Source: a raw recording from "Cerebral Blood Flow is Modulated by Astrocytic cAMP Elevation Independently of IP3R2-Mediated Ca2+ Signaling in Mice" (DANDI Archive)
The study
Astrocytes wrap the brain's blood vessels. The authors ask whether raising astrocyte cAMP with bPAC, a bacterial enzyme that makes cAMP under blue light, changes vessel diameter, and whether this needs calcium release through the IP3 receptor type 2.

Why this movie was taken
It is one of many recordings, from the control group compared with bPAC mice; what the controls express instead of bPAC is not stated. Male C57BL/6j mouse, 11 weeks, ketamine-xylazine anaesthesia; somatosensory cortex from above, one-photon macroscope. Left: fluorescence of a red astrocyte calcium indicator, brighter when calcium rises; vessels are dark and single cells are not resolved. Right: smoothed brightness change from the first 14 s (mid-grey none, white +20%, black -20%). A 25 ms blue-light pulse is expected at about 14 s, but its time is not stored in this file and is inferred from other recordings. The clip is an excerpt, 0 to 89.4 s, 150 frames about 0.6 s apart, each averaging three raw frames. Blood volume, movement and bleaching also alter brightness; motion and bleaching are uncorrected. Scale not recorded; the view may be rotated or mirrored.

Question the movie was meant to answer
In a control mouse, does the astrocyte calcium signal or the appearance of the vessels change around or after the blue-light pulse, and if so, when and where?

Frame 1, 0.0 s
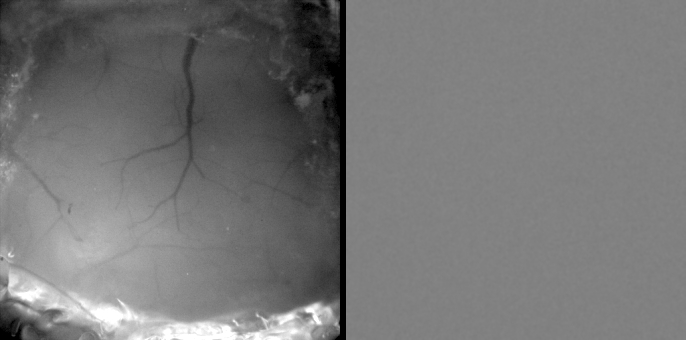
Astrocytes in this anaesthetised mouse's somatosensory cortex are at rest, with the indicator close to its baseline average everywhere: the change map is an even grey, with no patch of cells or vessel territory standing out. Because that map is referenced to the first 14 s, it rules out a large departure now but says nothing about absolute calcium. Ketamine-xylazine probably contributes to the quiet, since in other work anaesthesia dampens astrocyte calcium signals (PMC8172593).

The astrocytes form a continuous network whose endfeet ensheath the vessels, and here their pooled indicator light makes the diffuse glow of the tissue. Blood carries no indicator and haemoglobin absorbs light, so a large surface vessel and its tapering branches appear as dark lines, with finer vessels around them. Shape alone does not settle whether the trunk is an artery or a vein.

Astrocyte calcium rises mainly when IP3 receptor type 2 releases it from the endoplasmic reticulum (PMC12293227). Whether endfoot calcium then changes the tone of the contractile mural cells is disputed: some work links the two, while calcium raised optogenetically in astrocytes left vessel diameter unchanged (PMC10487464). The study asks whether bPAC-made cAMP engages this route. This animal is a control, so the pulse expected near 14 s tests light itself. That matters, because trains of blue light have dilated surface arterioles in opsin-free mice under this same anaesthetic (PMC5290324).

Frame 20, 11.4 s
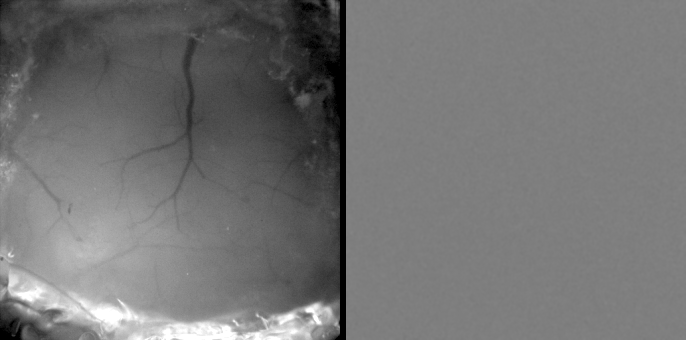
The astrocyte network stays at rest through the first 11 s, with no spontaneous calcium event large enough to see: the change map remains even, and no patch brightens, spreads or follows a vessel. The whole field dims by about half a percent, in the tissue and, a little less, in the bone around the window. Such a slight, shared drift fits bleaching of the indicator, perhaps with a small fall in illumination, better than a calcium fall confined to astrocytes.

The trunk and its branches keep the same course, and the trunk's apparent width holds to within about one percent, so the mural cells are probably holding a steady tone; changes in finer vessels could be missed at this resolution. Small, unsynchronised calcium signals in single processes or endfeet could also continue unseen, averaged away in the pooled light.

This quiet stretch precedes the expected pulse, so it gives a usable baseline: an abrupt or local departure near 14 s would stand out from the slow drift.

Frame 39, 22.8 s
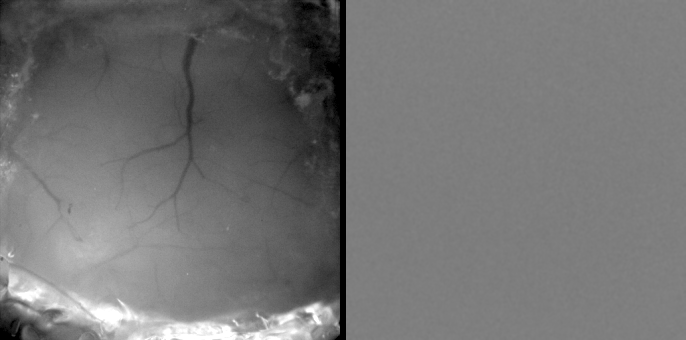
The astrocyte network stays at rest through the time the blue pulse is expected and for about 9 s after it. No patch or vessel territory brightens. The pace is informative: in a bPAC mouse of the same dataset, given a 25 ms pulse expected at the same time, the signal begins to climb by about 17 s and is near its peak, over a quarter above baseline, by 22.8 s. Nothing of that kind appears here, so blue light alone triggers no large early response, provided the pulse arrived. No flash marks it, but none is visible in that bPAC recording either, so its absence says little about delivery.

The trunk and its branches keep their apparent width, and no darkening suggests a marked rise in blood volume. This bears on a known side effect, since stronger trains of blue light dilate cortical surface arterioles in opsin-free mice (PMC5290324); no such effect shows here, though small diameter changes or a slower response remain possible.

The slow dimming continues without a break at the pulse, by another one to two tenths of a percent in the tissue, which fits gradual bleaching.

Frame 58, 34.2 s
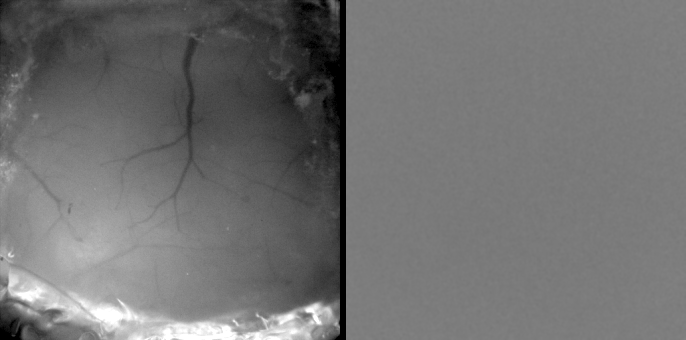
The astrocyte network stays quiet through about 20 s after the expected pulse. No patch or vessel territory brightens, so there is still no sign of a large calcium release, and this now covers a slower build-up as well as the early response. This is what would be expected if blue light alone does not raise astrocyte cAMP enough to engage calcium stores, though the recording measures no cAMP, and scattered endfoot signals could still be lost in the pooled light.

The trunk and its branches keep their apparent width, and no darkening follows their course, so the mural cells probably hold their tone. In other work, cortical arterioles dilate within about a second of sensory stimulation and peak in about three (PMC10487464), so a strong dilation should have shown by now.

The tissue dims by a further few tenths of a percent, to about three quarters of a percent below baseline, clearly beyond frame-to-frame flicker. The loss is roughly half as large over the bone at the window's edge, so most of it arises in the labelled tissue. Bleaching explains this most simply; slightly more blood or lower resting calcium could contribute.

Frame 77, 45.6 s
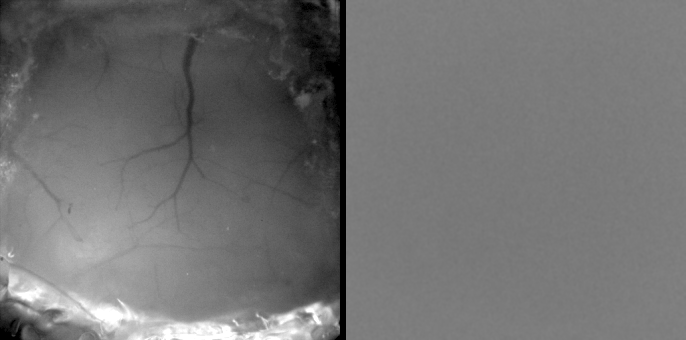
The astrocyte network shows no calcium rise through about 31 s after the expected pulse: no patch or vessel territory brightens. The labelled tissue instead keeps losing light slowly, to about one percent below baseline, while the bone around the window barely changes over this interval. A loss concentrated where the indicator is fits bleaching. The trunk and branches keep their apparent width, so mural tone is probably steady.

This extends the quiet into the period when a slow cAMP effect could still matter. In frog oocytes, bPAC's activity after a half-second flash decays with a time constant of about 10 s (PMC8522238), so a brief flash can keep cAMP production going well after the light ends. This control shows no large calcium or vascular change on that timescale, giving a nearly flat, slowly falling reference for bPAC mice. It cannot show whether cAMP stayed low, nor exclude weak endfoot signals or small diameter changes.

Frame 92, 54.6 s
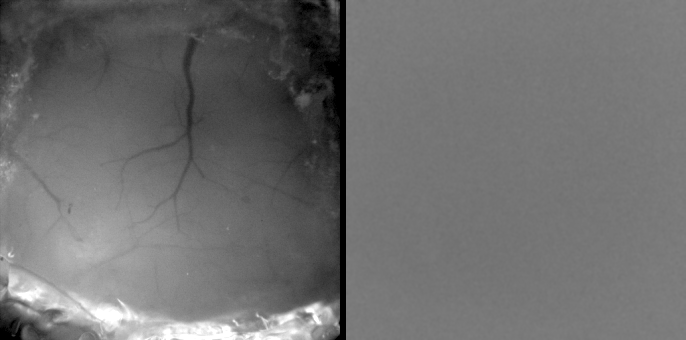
The astrocyte network still shows no calcium rise at about 40 s after the expected pulse. The tissue dims by about half a percent over these 9 s, leaving it close to 1.5 percent below baseline, but not smoothly: most of the loss comes as a small step between about 49 and 51 s. The bone around the window drops by nearly as much at the same moment, so the step probably reflects a change in illumination or focus rather than calcium falling in astrocytes or blood filling the cortex.

The slower drift beneath it is different. It is strongest in the brightest, presumably best-labelled tissue and weaker toward every edge of the window, and it follows no vessel or cell territory. That pattern fits bleaching of the indicator over a steadier background of other light. A small rise in blood volume or a slight fall in resting calcium could add to it. The trunk and its branches keep their apparent width through the step and after it, so nothing points to a marked dilation, and mural tone is probably unchanged within the limits of this view.

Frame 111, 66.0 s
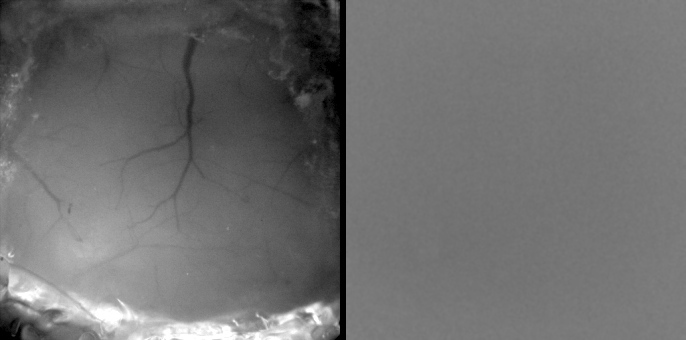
The astrocyte network remains without a calcium response about 52 s after the expected pulse. A small area at the tip of the small vessel beside the main tree looks relatively bright in the change map, but it is not brightening: it is losing light too, only more slowly than the tissue around it. By 66 s it lags its neighbours by about 0.3 percent, slightly more than at the start of this interval. A lag that widens gradually as the tissue dims is not how a spontaneous astrocyte calcium event behaves; local tissue with less bleachable indicator is likelier.

Elsewhere the labelled tissue falls by about another quarter percent, to about 1.75 percent below baseline, most in the brightest tissue and least over the bone around the window. This continued, patterned loss supports bleaching. The trunk also dims slightly less than the tissue beside it, by about 0.2 percent, as expected where blood covers the indicator. Its apparent width is unchanged, so mural tone is probably steady.

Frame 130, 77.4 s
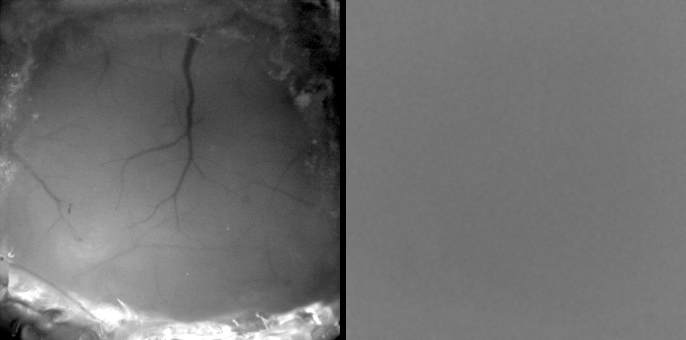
The astrocyte network stays quiet to about 63 s after the expected pulse, with no calcium rise that builds, spreads or follows a vessel. The area at the tip of the small side vessel still dims more slowly than its surroundings, and its lag has widened only slightly, to about a third of a percent. A spontaneous calcium rise shared by neighbouring astrocytes would be expected to peak and fade over seconds, so this slow divergence argues for a lasting local difference in indicator or tissue rather than a calcium signal.

The labelled tissue loses another quarter percent or so, reaching about 2 percent below baseline, still least near the window's edges and over bone. The loss has not levelled off. Bleaching remains the simplest cause, with small changes in blood volume or resting calcium possible. The trunk and branches keep their apparent width, and no darkening follows them: the trunk has dimmed slightly less than the tissue beside it. The mural cells therefore show no sign of a delayed, marked dilation or constriction.

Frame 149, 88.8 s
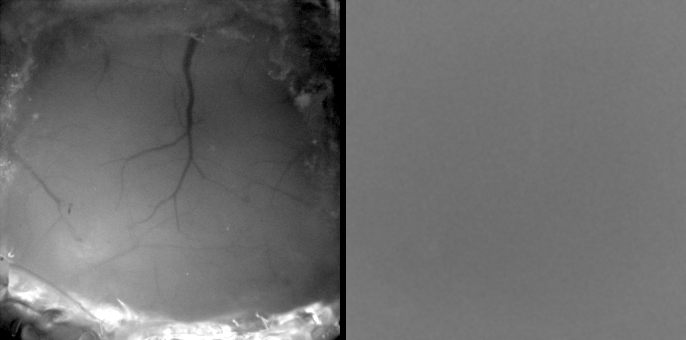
The astrocyte network ends the clip as quiet as it began, with no calcium rise that builds or spreads by about 75 s after the expected pulse. The labelled tissue dims by a further few tenths of a percent, leaving it about 2.4 percent below baseline and close to 2.8 percent in the brightest part, against about 1.4 percent over bone. The dimming continues at much the same slow pace, as bleaching would. Vessel contrast has fallen by about 5 percent alongside it. That fits a weakening indicator glow around the vessels; filling with more blood would be expected to deepen their contrast.

The area at the small side vessel's tip still lags its surroundings by about a third of a percent. The view has not shifted measurably, so movement is an unlikely cause. A fixed patch of tissue with less bleachable indicator is likelier than an astrocyte calcium event.

The trunk keeps its apparent width to within about one percent. This control therefore shows no clear calcium or vascular response, provided the pulse came when expected; weak endfoot signals and small changes in finer vessels remain untested.

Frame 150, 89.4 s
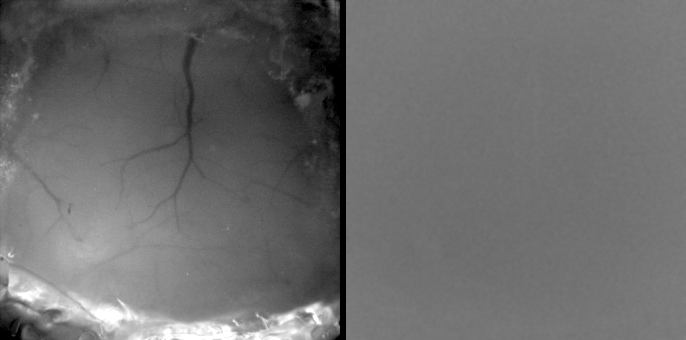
The astrocyte network does not visibly change over this last 0.6 s. The labelled tissue stays about 2.4 percent below baseline, and the small differences from the previous frame are flicker, with no patch that follows a vessel or could be a group of astrocytes raising calcium.

The trunk and its branches keep their course and apparent width, giving no sign of a change in mural tone. An interval this short is too brief to test a slow cAMP or vascular effect, so it leaves the conclusion unchanged: no clear calcium or vessel response in this control, if the pulse came near 14 s.

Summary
Astrocytes form a network whose endfeet ensheath cortical vessels. Calcium released inside them through IP3 receptor type 2 has been linked to vessel tone, though raising astrocyte calcium with light did not change diameter in one study (PMC10487464). Here their pooled indicator light reports calcium, while blood makes the vessels dark.

The network was quiet throughout. No tissue region or vessel territory brightened around the expected pulse or by 89.4 s, about 75 s after it. Instead the labelled tissue dimmed slowly from the first seconds, to about 1 percent below baseline at 45 s, 1.5 percent at 54.6 s and 2.4 percent at the end, with about half as much loss over the surrounding bone. A small step near 50 s was almost as large over bone, so it was probably illumination or focus. Bleaching is the likeliest cause of the slow loss, though changes in blood or resting calcium could contribute. The trunk kept its apparent width to within about one percent, so mural tone was probably steady.

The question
No clear calcium response or vessel change appears around or after the expected pulse, and the dimming has no onset at 14 s. By contrast, a bPAC mouse in the same dataset brightened from about 17 s to a peak 28 percent above baseline near 23 s. A local rise of about 0.3 percent lasting several seconds would probably have been detected here over a patch well under a tenth of the window's width.

The movie answers the question partly. It argues against a large, widespread response, and against a strong direct effect of light on the trunk, which matters because light trains dilate arterioles in opsin-free mice under ketamine-xylazine (PMC5290324). But delivery of the pulse is unconfirmed: no flash is visible, though none was visible in the bPAC recording either. Single-endfoot signals and small changes in finer vessels could be missed, and whether the trunk is an artery is not known. One control animal cannot show what bPAC does, and cAMP was not measured.

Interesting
The dimming is strongest in the brightest tissue and weaker toward every edge of the window. The other controls checked show the same central pattern, losing between about 2 and 7 percent. I am sure of the gradient and fairly sure that bleaching of the indicator over a steadier background explains it, since vessel contrast fell with it, by about 5 percent, where more blood should raise contrast. Imaging a calcium-insensitive red protein alongside haemoglobin absorption would test this.

A small area at the side vessel's tip loses light more slowly than its surroundings, by about a third of a percent at the end, and the lag grows smoothly from early in the clip. The same place lags in two other recordings of this mouse, and a dark blotch lies there in one made about a week earlier. Scarred or bruised tissue with less indicator is probable; a calcium event is unlikely. Histology of that spot would tell. The trunk lags its neighbours by about 0.2 percent, as expected where blood covers the indicator.

No spontaneous calcium wave is seen in 89 s. Anaesthesia may suppress such activity (PMC8172593), or pooling may hide it. I am confident that no large wave occurred, but not of the reason. Recording the same mouse awake, with cellular resolution, would tell.

